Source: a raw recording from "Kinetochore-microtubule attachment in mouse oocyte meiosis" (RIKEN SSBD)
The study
The authors ask how the stability of kinetochore-microtubule attachments is regulated in space and time during meiosis I in mouse oocytes, including the part played by Aurora B and C kinases.

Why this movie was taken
It is one of a set of recordings of oocytes expressing an H2B-tagged FRET sensor of Aurora B/C activity, apparently made to follow the sensor around addition of the Aurora inhibitor AZD1152. The archive gives 500 nM, added 1.5 h after nuclear envelope breakdown. The frame of addition and the stage at the first frame are not recorded, and it is unsure whether this oocyte was treated or is an untreated control. Left: confocal fluorescence, maximum projection of 5 planes 5 µm apart; green is the donor channel, magenta the acceptor channel, scaled separately, so hue is not a calibrated ratio. Right: transmitted light, middle plane. 47 frames, about 5.03 min apart, 0 to 231.3 min; 0.119 µm per pixel, field 30 µm. Images are smoothed with fixed contrast; bleaching is uncorrected. Whole-field jumps are probably microscope re-centring.

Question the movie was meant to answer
Does the signal of the chromosome-targeted Aurora B/C sensor change over time during meiosis, and does the inhibitor affect it?

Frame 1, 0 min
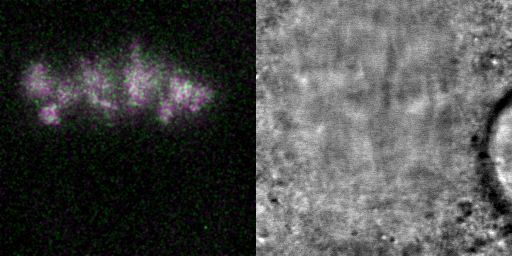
This is a mouse oocyte in meiosis I, with its 20 bivalents (paired homologous chromosomes) lit by the H2B-tagged sensor. A spindle built without centrosomes must attach the homologues of each bivalent to opposite poles. Aurora B and C, concentrated near centromeres and along chromosomes, phosphorylate kinetochore proteins such as Ndc80 and loosen microtubule grip, so that wrong attachments can be corrected; phosphatases oppose them. The sensor carries a substrate between two fluorophores, so phosphorylation changes energy transfer from donor to acceptor. It reports the kinase-phosphatase balance at chromatin rather than attachment itself. If AZD1152 is added, that balance should shift toward dephosphorylation.

The bivalents have already gathered into a ragged band about 22 µm long, with clumps protruding from it and no separated chromosome sets. This fits prometaphase, probably with the band seen roughly edge-on, before a tight metaphase plate forms. The surrounding cytoplasm is smooth and faintly striated, with granules mostly at its margins, as expected where a spindle excludes organelles, although microtubules are not labelled. The large refractile body beside it is probably an oil droplet left by microinjection. Donor and acceptor both mark the chromatin, but this single frame cannot give kinase activity or reveal whether inhibitor is present.

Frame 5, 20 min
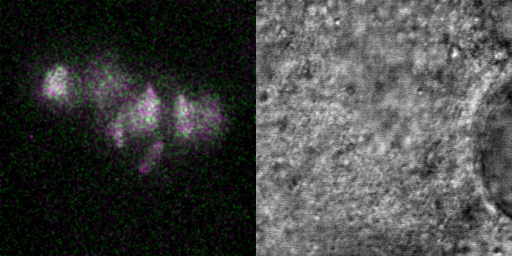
The bivalents are still being moved and sorted, and have not settled on a tight plate. Over 20 min the band stays about 22 µm long but tilts and breaks into changing clumps, while the group at one end packs into a compact ball by 15 min. This is what prometaphase would produce as kinetochores and chromosome arms are pulled and pushed by microtubules whose grip is still changing. The tilt probably reflects rotation of the spindle or whole oocyte.

At 20 min an elongated chromatin body, about 4 µm long, lies off the band, roughly across its length. It could be a single bivalent stretched between poles but not yet aligned. However, the focal plane shifts at this frame, as the droplet's reversed contrast shows, so it may only have come into view. The newly granular cytoplasm likewise does not show spindle loss.

Both sensor channels remain on chromatin, with no clear shift that would indicate changed Aurora B/C activity.

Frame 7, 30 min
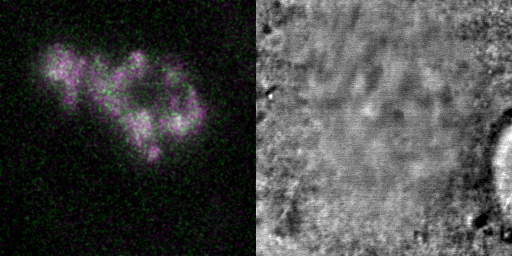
The bivalents are still unaligned, and those at one side now look arranged around an open centre. By 25 min the band has broadened into a looser mass, and by 30 min part of it forms a ring about 11 µm across with a chromatin-poor core of 4-5 µm. In mouse oocytes, bivalents are known to collect in a belt around the young spindle before moving inward to the plate. This ring is probably part of such a belt seen obliquely, although rotation or a changed focal plane could expose an existing hollow.

The compact ball at the other end has loosened into a lobed, trailing cluster, so its packing was transient or depended on viewing angle. The outlying body now looks like a short knob joined to the central clump; if it is the same bivalent, it may have been drawn in.

The smooth, granule-poor zone is visible again, supporting a persisting spindle. Neither sensor channel shows a clear relative change.

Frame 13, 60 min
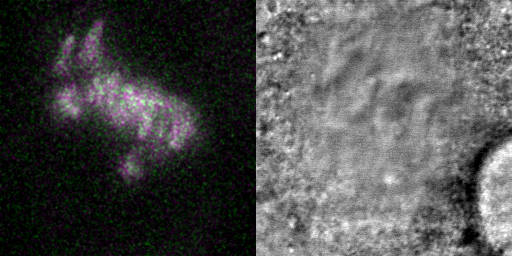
Most bivalents now lie in one band across the spindle, while a few remain stranded off it. The open-centred arrangement is lost by 35-45 min, through inward movement or a changed viewing angle. After shifting between looser clumps, the main mass becomes a straighter, denser band by 60 min, about 14-15 µm long. The whole array has also shortened slightly, from about 23 to 20 µm, as a belt drawing inward would.

At one end, a protrusion at 50 min resolves by 55 min into two parallel rods, each about 5 µm long and lying nearly across the band, in line with the striations of the granule-poor zone. They are probably whole bivalents stretched along the spindle axis by opposing microtubule pulls, yet displaced toward one pole. A separate body lies on the opposite side. In mouse oocytes, stable kinetochore attachments are known to form late, after many corrections; these outliers may still be undergoing that correction, but attachments are not visible.

The granule-poor spindle region persists. The acceptor is about 5% stronger relative to the donor at 50-60 min than in the first 20 min. Unequal bleaching, maturing acceptor or a slight loss of sensor phosphorylation could each produce so small and gradual a change, so it does not show that inhibitor is present.

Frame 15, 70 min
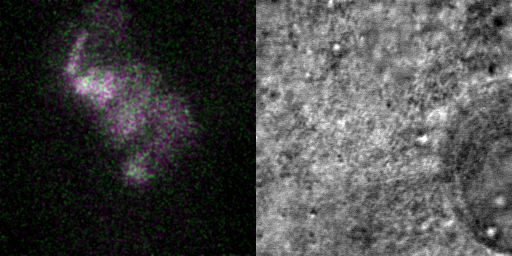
The bivalents still lack a stable common plate. The compact band at 60 min separates into several clumps by 65 min, spread over about 16 µm. Chromosomes are probably still shifting as microtubule pulls on them change, although slight rotation could also open gaps between clumps, and the whole array does turn by roughly 10° between 55 and 65 min.

The two rods beside one end of the band keep their orientation at 65 min, with their tips closer together, while the rounded body next to them now abuts the main mass. On the opposite side, the outlier persists, with faint chromatin reaching toward it from the band. This persistence suggests that alignment is slow for these bivalents, but does not show wrong attachment.

At 70 min a focal shift, evident from the droplet, blurs most chromatin and hides the smooth spindle zone, so neither chromosome dispersal nor spindle loss can be inferred. One rod and the outlier remain recognizable. Donor and acceptor dim together by about a quarter and keep the same ratio, so the dimming is a loss of focus and not a response of Aurora B/C.

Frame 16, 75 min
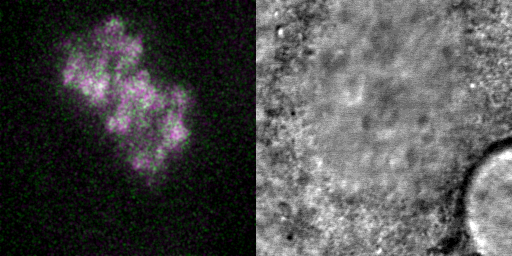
The spindle is still in place, and the bivalents remain spread across it rather than held on one tight plate. The broad granule-poor zone is back around the chromatin at 75 min, which supports reading its absence at 70 min as a focal effect.

The bivalents now form a lumpy mass about 19 µm long and 10 µm wide. Its long axis has turned by about 50° since the start, and the striations of the spindle zone have turned the same way by some 35-45°, so the mass still lies roughly across them. This is what a belt of bivalents seen edge-on would do if spindle and chromosomes rotate together. The oil droplet has moved only about 20° around the chromatin, so the spindle probably turns partly within the oocyte.

At one end, clumps surround a dimmer centre 2-3 µm across, and the former outlier's position is now occupied by part of this rim. At the other end, two groups enclose a dim gap, and the two rods can no longer be identified. The bivalents are probably still being repositioned by changing microtubule pulls, but the return of open centres also fits a belt seen at a new tilt, so the earlier ring need not have been lost through inward movement.

Both sensor channels stay on chromatin at the same ratio as at 60-65 min, so no change in Aurora B/C activity is apparent.

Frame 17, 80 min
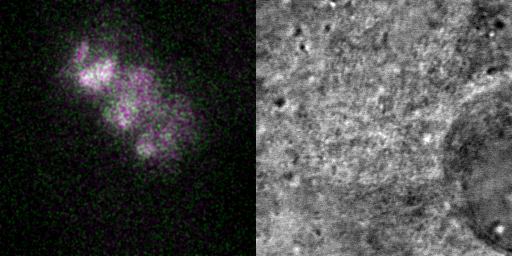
The bivalents show no clear rearrangement over these 5 min. The chromatin keeps nearly the same slant and an overall length of about 18 µm, so the spindle probably has not turned much and the bivalents are still not confined to a tight plate.

The focal plane has shifted again, as the droplet's altered edge shows. Most of the chromatin therefore blurs into three connected masses, and neither the lost open centres nor the vanished smooth zone means that the bivalents closed up or the spindle broke down.

The group at one end stays sharper: a compact clump 4-5 µm across with a short rod, about 3 µm long, beside it. These bivalents probably lie at a different depth from the rest, consistent with chromosomes spread through the spindle's thickness. The rod may be one of the earlier pair, still off the main mass, but its identity cannot be followed through 75 min.

The ratio of acceptor to donor is the same as at 75 min, and the blurred masses do not differ from the sharp clump beyond the noise, so Aurora B/C activity shows no change here.

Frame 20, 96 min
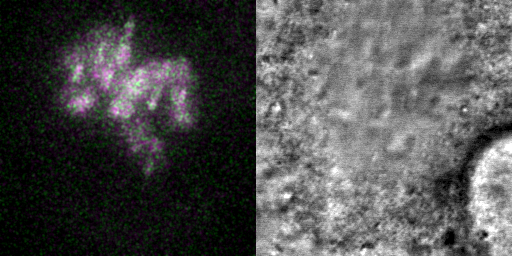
The bivalents remain scattered through the spindle, with no tight metaphase plate. The slanted row still shows three separated groups at 85 min, but by 91 min two of them lie in a broader mass with one clump apart. At 96 min sharper focus resolves a lobed spread about 14 by 18 µm. Chromosome movement or spindle rotation could have broadened it, and the focal change makes these hard to separate.

Several bivalents now appear as rods 3-5 µm long, including a thin one projecting outward and others hanging from an arch around a chromatin-poor gap. Many point roughly the same way, probably because microtubules pull them along a common spindle axis. Their different positions along that direction suggest that stretching precedes alignment here, although it does not prove correct attachment to both poles.

The broad granule-poor zone again surrounds the chromatin, supporting a persistent spindle. The ratio of the two sensor channels stays level, so no inhibitor effect is evident.

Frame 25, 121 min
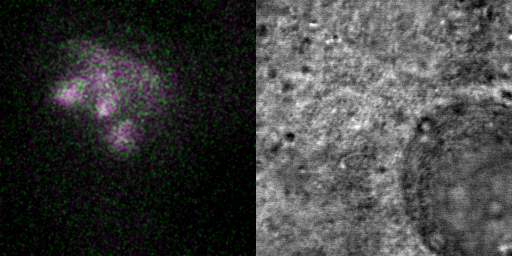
The bivalents are still being shifted individually inside a persistent spindle, and the band-like array is being lost. By 111-116 min the chromatin reaches about 15 µm along the striations of the spindle zone as well as across them, where in the first 90 min it reached only 10-13 µm along them. Either bivalents have spread toward the poles, or the belt has tilted toward the viewer.

From 96 to 116 min the overall arrangement is otherwise kept. The outer leg of the earlier arch loses its link to the neighbouring arm and by 111-116 min lies apart as a rod about 4 µm long, probably one or two bivalents. Meanwhile the trailing group, separate at 101 min, joins the central mass. Such opposite movements fit microtubule pulls still changing from one bivalent to the next, although overlap in projection could contribute. Loss of Aurora B/C activity is known to leave chromosomes misaligned in mouse oocytes (PMC3937256), but here the disorder was present from the start and does not identify treatment.

At 121 min a large focal shift, shown by the droplet's changed outline, leaves only three clumps sharp, probably those at one depth. The lost smooth zone and isolated rod are therefore not events. Both channels on chromatin have brightened together by about a fifth between 75 and 116 min, so more sensor is probably accumulating or the chromatin is packing tighter, while their ratio stays level even at 121 min.

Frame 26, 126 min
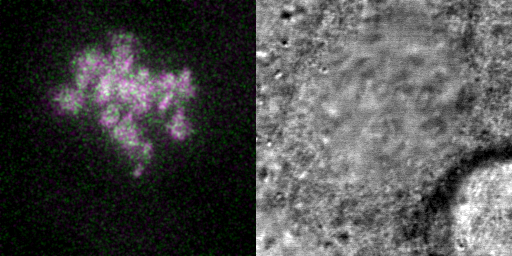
The spindle is intact and the bivalents are still spread through it, so the blurred clumps and missing smooth zone at 121 min were indeed focal effects. With focus restored, a broad granule-poor region again surrounds a lobed chromatin mass about 17 µm across, much as before the shift. More than two hours into the recording there is still no tight plate.

A separate chromatin body, 3-4 µm long, lies off one side of the mass and is probably the rod isolated at 111-116 min. If so, it has stayed off the main mass for at least 10 min, which suggests slow alignment but does not show a wrong attachment. At the trailing end, chromatin tapers into a thin, bent strand about 4 µm long. This may be a bivalent, or its arm, drawn out by microtubule pull, although overlap at this resolution could also produce it. Nothing indicates that homologues have separated.

Donor and acceptor both recover their brightness, and their ratio is the same before, during and after the defocus, so kinase activity at chromatin shows no change.

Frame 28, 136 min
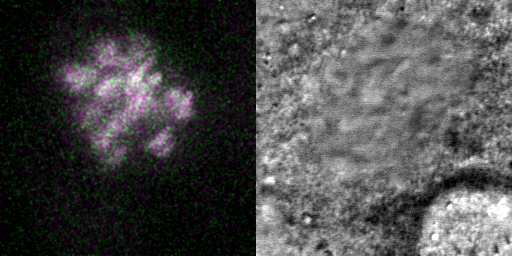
The chromosome array has turned mostly as a unit while its bivalents stay unaligned. From 126 to 136 min the outer clumps, the isolated rod and the trailing end all shift around a common centre by roughly 20-25°, and the oil droplet swings the same way. A shared turn of chromatin and droplet points to rotation of the whole oocyte or its inner cytoplasm, rather than microtubules moving bivalents one by one.

Within that turn, some local changes remain. The isolated rod keeps its distance from the mass, now probably for about 25 min if it is the same body. The thin strand fades by 131 min and is gone by 136 min, either retracted or lost in depth, so it is weak evidence for sustained pulling. The neighbouring side arm has become a compact clump behind a narrow gap.

The smooth spindle zone persists, and its striations run roughly parallel to the rod and to a central chromatin streak, consistent with a shared spindle axis. No sensor shift stands out from the noise.

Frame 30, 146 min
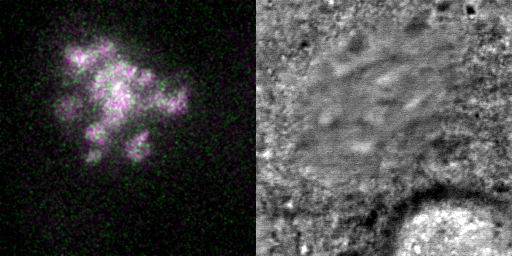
Some bivalents are collecting into a row across the probable spindle axis, while others remain on one side of it. By 146 min, separate central clumps have merged into a dense mass, and a narrow arm now bridges the gap to the side clump, giving a row about 15 µm long. It lies roughly across the striations in the smooth spindle zone, as a forming plate would. Overlap in projection could also produce it, and the row at 60 min did not last.

The isolated rod, a leg of chromatin with a small detached tip, and a faint body all lie on the same side of the row, probably toward one pole. If the rod is the same body, it has stayed apart for about 35 min. The faint body may only be at another depth.

The shared turn of chromosomes and droplet slows: both move on by less than 10°, nearly all of it before 141 min. Over the last 5 min the changes are therefore mostly local ones among the bivalents. The ratio of the two sensor channels stays level.

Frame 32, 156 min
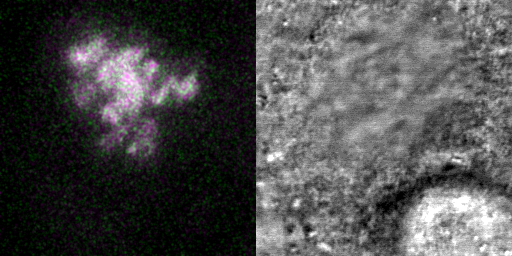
The bivalents still move between closer and looser arrangements, and the row seen at 146 min does not consolidate into a plate. At 151 min the side clump draws against the central mass, but by 156 min it extends outward again as a zigzag arm, with a short rod about 2-3 µm long beside an outer clump. The row returns to nearly its former length, 15-16 µm. Microtubule pulls that are not yet balanced could produce this in-and-out movement, as could a small tilt.

On the probable poleward side, the isolated rod lies closer to the mass at 151 min, then becomes part of a dim, lobed group by 156 min. It may be moving inward, but its weaker, blurred signal also fits a change in depth, so alignment is not established.

The granule-poor zone and its oblique striations persist, supporting an intact spindle. The shared rotation no longer continues clearly. Donor and acceptor show no convincing relative shift, and homologues have not visibly separated.

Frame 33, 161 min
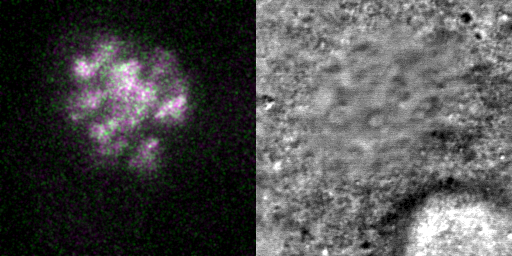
The bivalents now appear spread through a rounder volume, about 14 by 16 µm, instead of along a row, so a plate has still not formed. The dense central mass of 156 min opens into separate clumps, and faint chromatin appears at a rim that looked empty before. So many parts changing within 5 min suggests a spindle tilt or depth change more than each bivalent moving alone.

Several of the clumps are elongated in the same oblique direction, parallel to the striations seen at 156 min. The zigzag arm now looks like one rod about 4 µm long. This common orientation fits bivalents stretched along the spindle axis at different positions, although it cannot show which attachments are correct. On the probable poleward side, a body with a bright tip remains off the mass, weakening the idea that the isolated rod was moving in.

The granule-poor zone persists, but rounded spots largely replace its striations, also consistent with a new tilt or plane. The sensor channels show no convincing shift.

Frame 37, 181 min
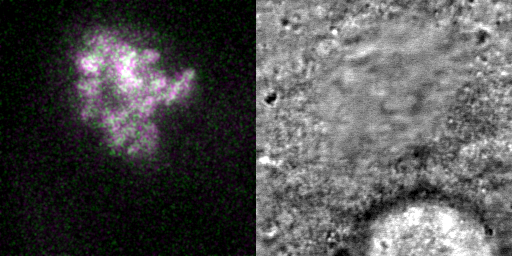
The bivalents on the side facing the droplet are drawn into the main mass, but a common plate still does not form. Their two hanging legs stay distinct until 176 min and then merge with the neighbouring chromatin by 181 min. A faint body at the opposite rim also comes to lie against the mass from 166 min onward. Microtubules are probably moving these bivalents inward, although overlap in projection could close the same gaps.

Over the same period, one side arm stretches outward to a rod about 5 µm long, roughly parallel to the oblique striations in the spindle zone. This suggests one or more bivalents pulled along the spindle axis while still off-centre. A chromatin-poor centre 2-3 µm wide opens at 181 min, again fitting a belt of bivalents seen obliquely.

The droplet slides about 4 µm without the chromatin following, so this displacement is mainly cytoplasmic, unlike the earlier shared turn. Homologues have not separated. Both sensor channels are now about 40% brighter on chromatin than at 75 min, yet their ratio is unchanged, so more sensor per area but no shift in its phosphorylation is evident. Because the starting stage is unknown, the persistent misalignment cannot be called a delay or attributed to inhibitor.

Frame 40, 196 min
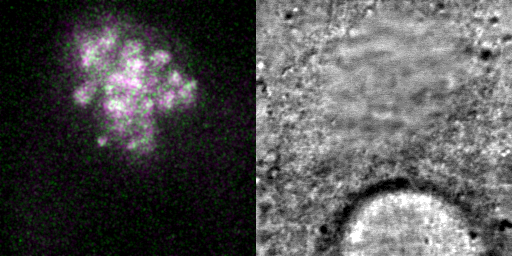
The chromosomes turn largely together while individual bivalents still separate from and rejoin the main mass. Between 181 and 196 min the side arm swings down, the bodies opposite it swing up, the droplet moves sideways by about 3 µm, and the spindle-zone striations go from oblique to nearly level. All turn the same way, by only about 10°, with most of the chromatin's turn in the last 5 min, so the oocyte or its inner cytoplasm is probably rotating again.

Before and during this turn, the 5 µm side arm breaks up by 186 min into shorter clumps and becomes a forked group about 4 µm wide, which argues against one bivalent held under steady stretch. The open centre is filled by 191 min, when a clump 2-3 µm wide and a smaller speck become distinct at the rim; both persist at 196 min. They could be bivalents still moving toward or away from the others, or parts exposed by tilt.

The spindle zone persists without a plate or homologue separation. Donor and acceptor show no convincing relative shift.

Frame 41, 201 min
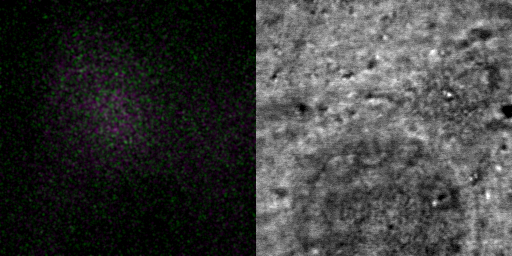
The state of the bivalents cannot be judged at 201 min, because nearly all the chromatin has gone out of focus. The clumps that were distinct at 196 min are now a faint haze over the same region, while the droplet loses its sharp edge and becomes a dim, dark disc. A shared change in chromatin and droplet points to a large focal shift. H2B is built into nucleosomes, so the sensor is unlikely to have left the chromosomes within 5 min.

Unlike at 121 min, not even a few clumps stay sharp, so the whole chromosome array probably lies outside the imaged depth. Granules now fill the area of the smooth spindle zone, as expected for a plane through cytoplasm above or below the spindle, so spindle breakdown cannot be inferred. Anaphase can be neither seen nor excluded here. The residual haze keeps the earlier ratio of acceptor to donor within its large error, so it gives no sign of changed Aurora B/C activity.

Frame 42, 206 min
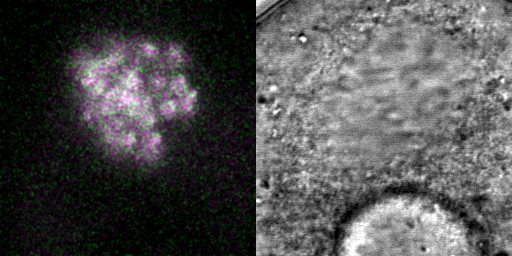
The chromosomes and spindle are still there, so the loss of signal at 201 min was a focal effect, and no anaphase happened unseen. At 206 min the sensor again marks chromatin spread over about 15 by 15 µm, inside a granule-poor zone with nearly level striations, as at 196 min. That zone is now little wider than the chromatin itself, whereas it filled most of the view at the start. The spindle may have become smaller in this section, or it may have tilted so that it is seen more end-on.

The bivalents still form no plate in this view. A dense but hazy mass holds most of them, while several clumps 1.5-2.5 µm wide sit apart along one side, partly separated by a chromatin-poor gap. These are probably single bivalents or parts of them, displaced along the spindle axis if the striations mark it. The two groups are very unequal and still partly linked, unlike segregated homologue sets.

The oocyte edge now lies about 7-8 µm from the chromatin. In mouse oocytes the spindle moves to the cortex late in meiosis I, but re-centring could equally have brought the edge into view. Donor and acceptor are both restored, without a convincing relative shift.

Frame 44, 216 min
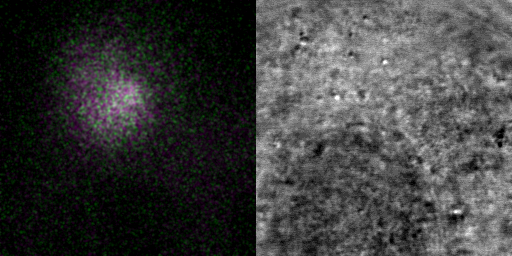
The bivalents are still spread through an intact spindle at 211 min, with no plate and no separated homologues. The clumps that sat apart along one side at 206 min now run into an arm that reaches the lower chromatin, and the gap behind them is narrower and less complete. Their rejoining further weakens any reading of them as a segregating set, and probably reflects shifting microtubule pulls or a small tilt. The array keeps its size, about 14 by 15 µm, while a tapered group protrudes at its lower end and the granule-poor zone persists.

At 216 min the state of the bivalents is again unknown. Chromatin becomes a haze, the droplet a dim disc and the oocyte edge disappears, as expected for the same kind of focal shift as at 201 min, so neither decondensation nor spindle loss can be inferred. The sensor shows no convincing shift at 211 min and cannot be judged at 216 min.

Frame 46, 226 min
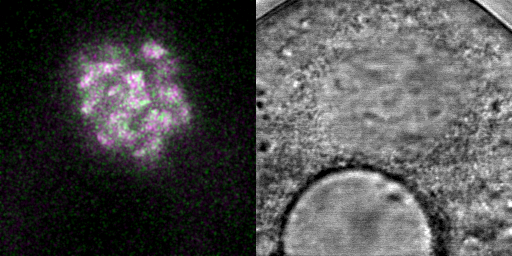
The bivalents are still within an intact spindle, with no sign that homologues have segregated. At 221 min the out-of-focus chromatin forms a two-lobed haze, but by 226 min it resolves into one array about 13 by 15 µm, so those lobes were not two departing chromosome sets.

Clumps and short rods lie all through this rounded array and at its rim, some separated by dim gaps. One clump 2-3 µm long sits toward the oocyte edge and could be a bivalent still off the main group. However, a nearly round array, filling a granule-poor zone that now barely extends beyond it, also fits a belt or plate seen face-on down a spindle viewed end-on, so "no plate" is too strong for this view. The short curved outlines in that zone overlap the chromatin and may be the bivalents themselves, which weakens the use of its striations as a guide to the spindle axis. The chromatin stays about 7 µm from the oocyte edge, as at 206 min, so it has not moved closer to the cortex.

Both sensor channels return on chromatin; the small differences between clumps are within the noise, so no Aurora B/C change is evident.

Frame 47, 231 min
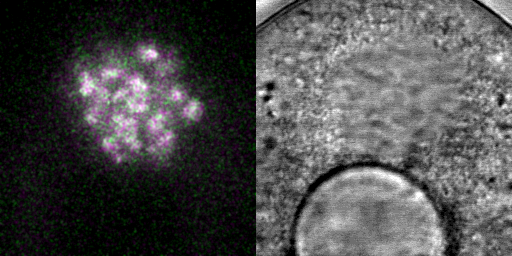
The bivalents end the recording still in one rounded array, about 14 by 15 µm, which nearly fills what remains of the granule-poor spindle zone, with no visible segregation of homologues. Most now appear as compact clumps 1.5-2.5 µm wide instead of the short rods at 226 min. Bivalents stretched along a spindle axis would look like this if viewed nearly end-on, which supports a face-on belt or plate, although a slight focal change could also sharpen them into dots.

The clump nearest the oocyte edge stays at the rim, and another about 2 µm wide now projects roughly 1 µm beyond the former side margin. Either may be a bivalent still off the main group. The droplet slides over 1 µm while the chromatin moves about half as far, so that displacement is largely cytoplasmic. No polar body forms, and the chromatin stays about 7 µm from the oocyte edge.

Donor and acceptor have both grown about 50% brighter on chromatin since the start, while their ratio ends within a few percent of where it began. More sensor, or denser chromatin, therefore explains the brightening better than changed Aurora B/C activity. Without a known treatment or a calibrated ratio, the inhibitor's effect remains unanswered.

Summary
In meiosis I, microtubules pull the two homologues of each bivalent toward opposite poles, while Aurora B/C kinases loosen wrong attachments and phosphatases oppose them. The H2B-tagged sensor reports that balance at chromatin.

The bivalents begin as a ragged band about 22 µm long, probably a prometaphase belt seen edge-on, lying across the striations of the spindle zone. From 25 to 75 min they shift between open rings, a compact band (60 min) and loose clumps, while the band turns by about 50° and stays roughly across the striations. At 96-116 min rods share an orientation, which fits stretching along the spindle axis, but the array spreads to about 15 µm both along and across that axis. A row at 146 min does not last. Through 196 min bivalents separate from and rejoin the mass while the array turns at times (notably 126-136 min). By 226-231 min they form a rounded array, possibly a belt or plate seen face-on.

The granule-poor spindle zone returns after every focal shift but shrinks, from most of the view to little more than the chromatin. Homologues never visibly segregate. Changing microtubule pulls probably drive the rearrangements, but tilt and overlap in projection contribute.

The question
The movie answers this in part. Both channels brighten together on chromatin, by about 50% from start to end, so sensor probably accumulates or chromatin packs tighter. Their background-corrected ratio rises only about 5% over the first hour and then stays level within noise, including the defocused frames. Unequal bleaching or acceptor maturation could explain so small a rise. A large change would have been visible: in a sister oocyte (L15) the same ratio doubles within about 40 min, as the donor falls. In HeLa cells, a chromatin-targeted Aurora B sensor gives a higher ratio when dephosphorylated (PMC4798973), so that change fits inhibition, if this sensor works alike.

The inhibitor's effect in this oocyte is not answered. A level ratio fits steady kinase activity, but equally a kinase already inhibited before the first frame: two other sisters (L20, L21) are also nearly level. Contrast is set for each movie, so absolute ratios cannot be compared between them. Calibrated ratios in treated and control oocytes, aligned to addition, are needed.

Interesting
1. The array alternates between nearly aligned and dispersed. In oocytes with impaired Aurora C, chromosomes oscillate between nearly aligned and misaligned (PMC3937256), but a belt around the spindle whose tilt changes could look the same; the recurring open centres (30, 75 and 181 min) and the round final array fit this. I am moderately confident in the belt. Finer z-stacks with labelled microtubules and kinetochores would separate the two.

2. The droplet moves about 80° around the chromatin over the movie, and the spindle-zone striations turn the same way by about as much. The whole oocyte or its cytoplasm probably rotates. The parts do not always move together: the spindle leads early (0-75 min), and the droplet slides alone at 161-181 and largely so at 226-231 min. Tracking the oocyte edge, granules and spindle together, with and without actin inhibition, would test this.

3. Anaphase is absent for 231 min, whereas all three sister oocytes bulge out a polar body in the same recording time, from about 161 min (L20), 206 min (L21) and 226 min (L15). In L20 it is drawn back by about 206 min, a failure described for oocytes in pan-Aurora inhibitors including AZD1152 (PMC3937256). This oocyte does not show that outcome. It may be at an earlier stage, held by the spindle checkpoint, or arrested with misaligned bivalents as about 60% of oocytes with impaired Aurora C are (PMC3937256). The absence is sure, but a delay is not. Timing from nuclear envelope breakdown, with securin or cyclin B reporters, would distinguish these.

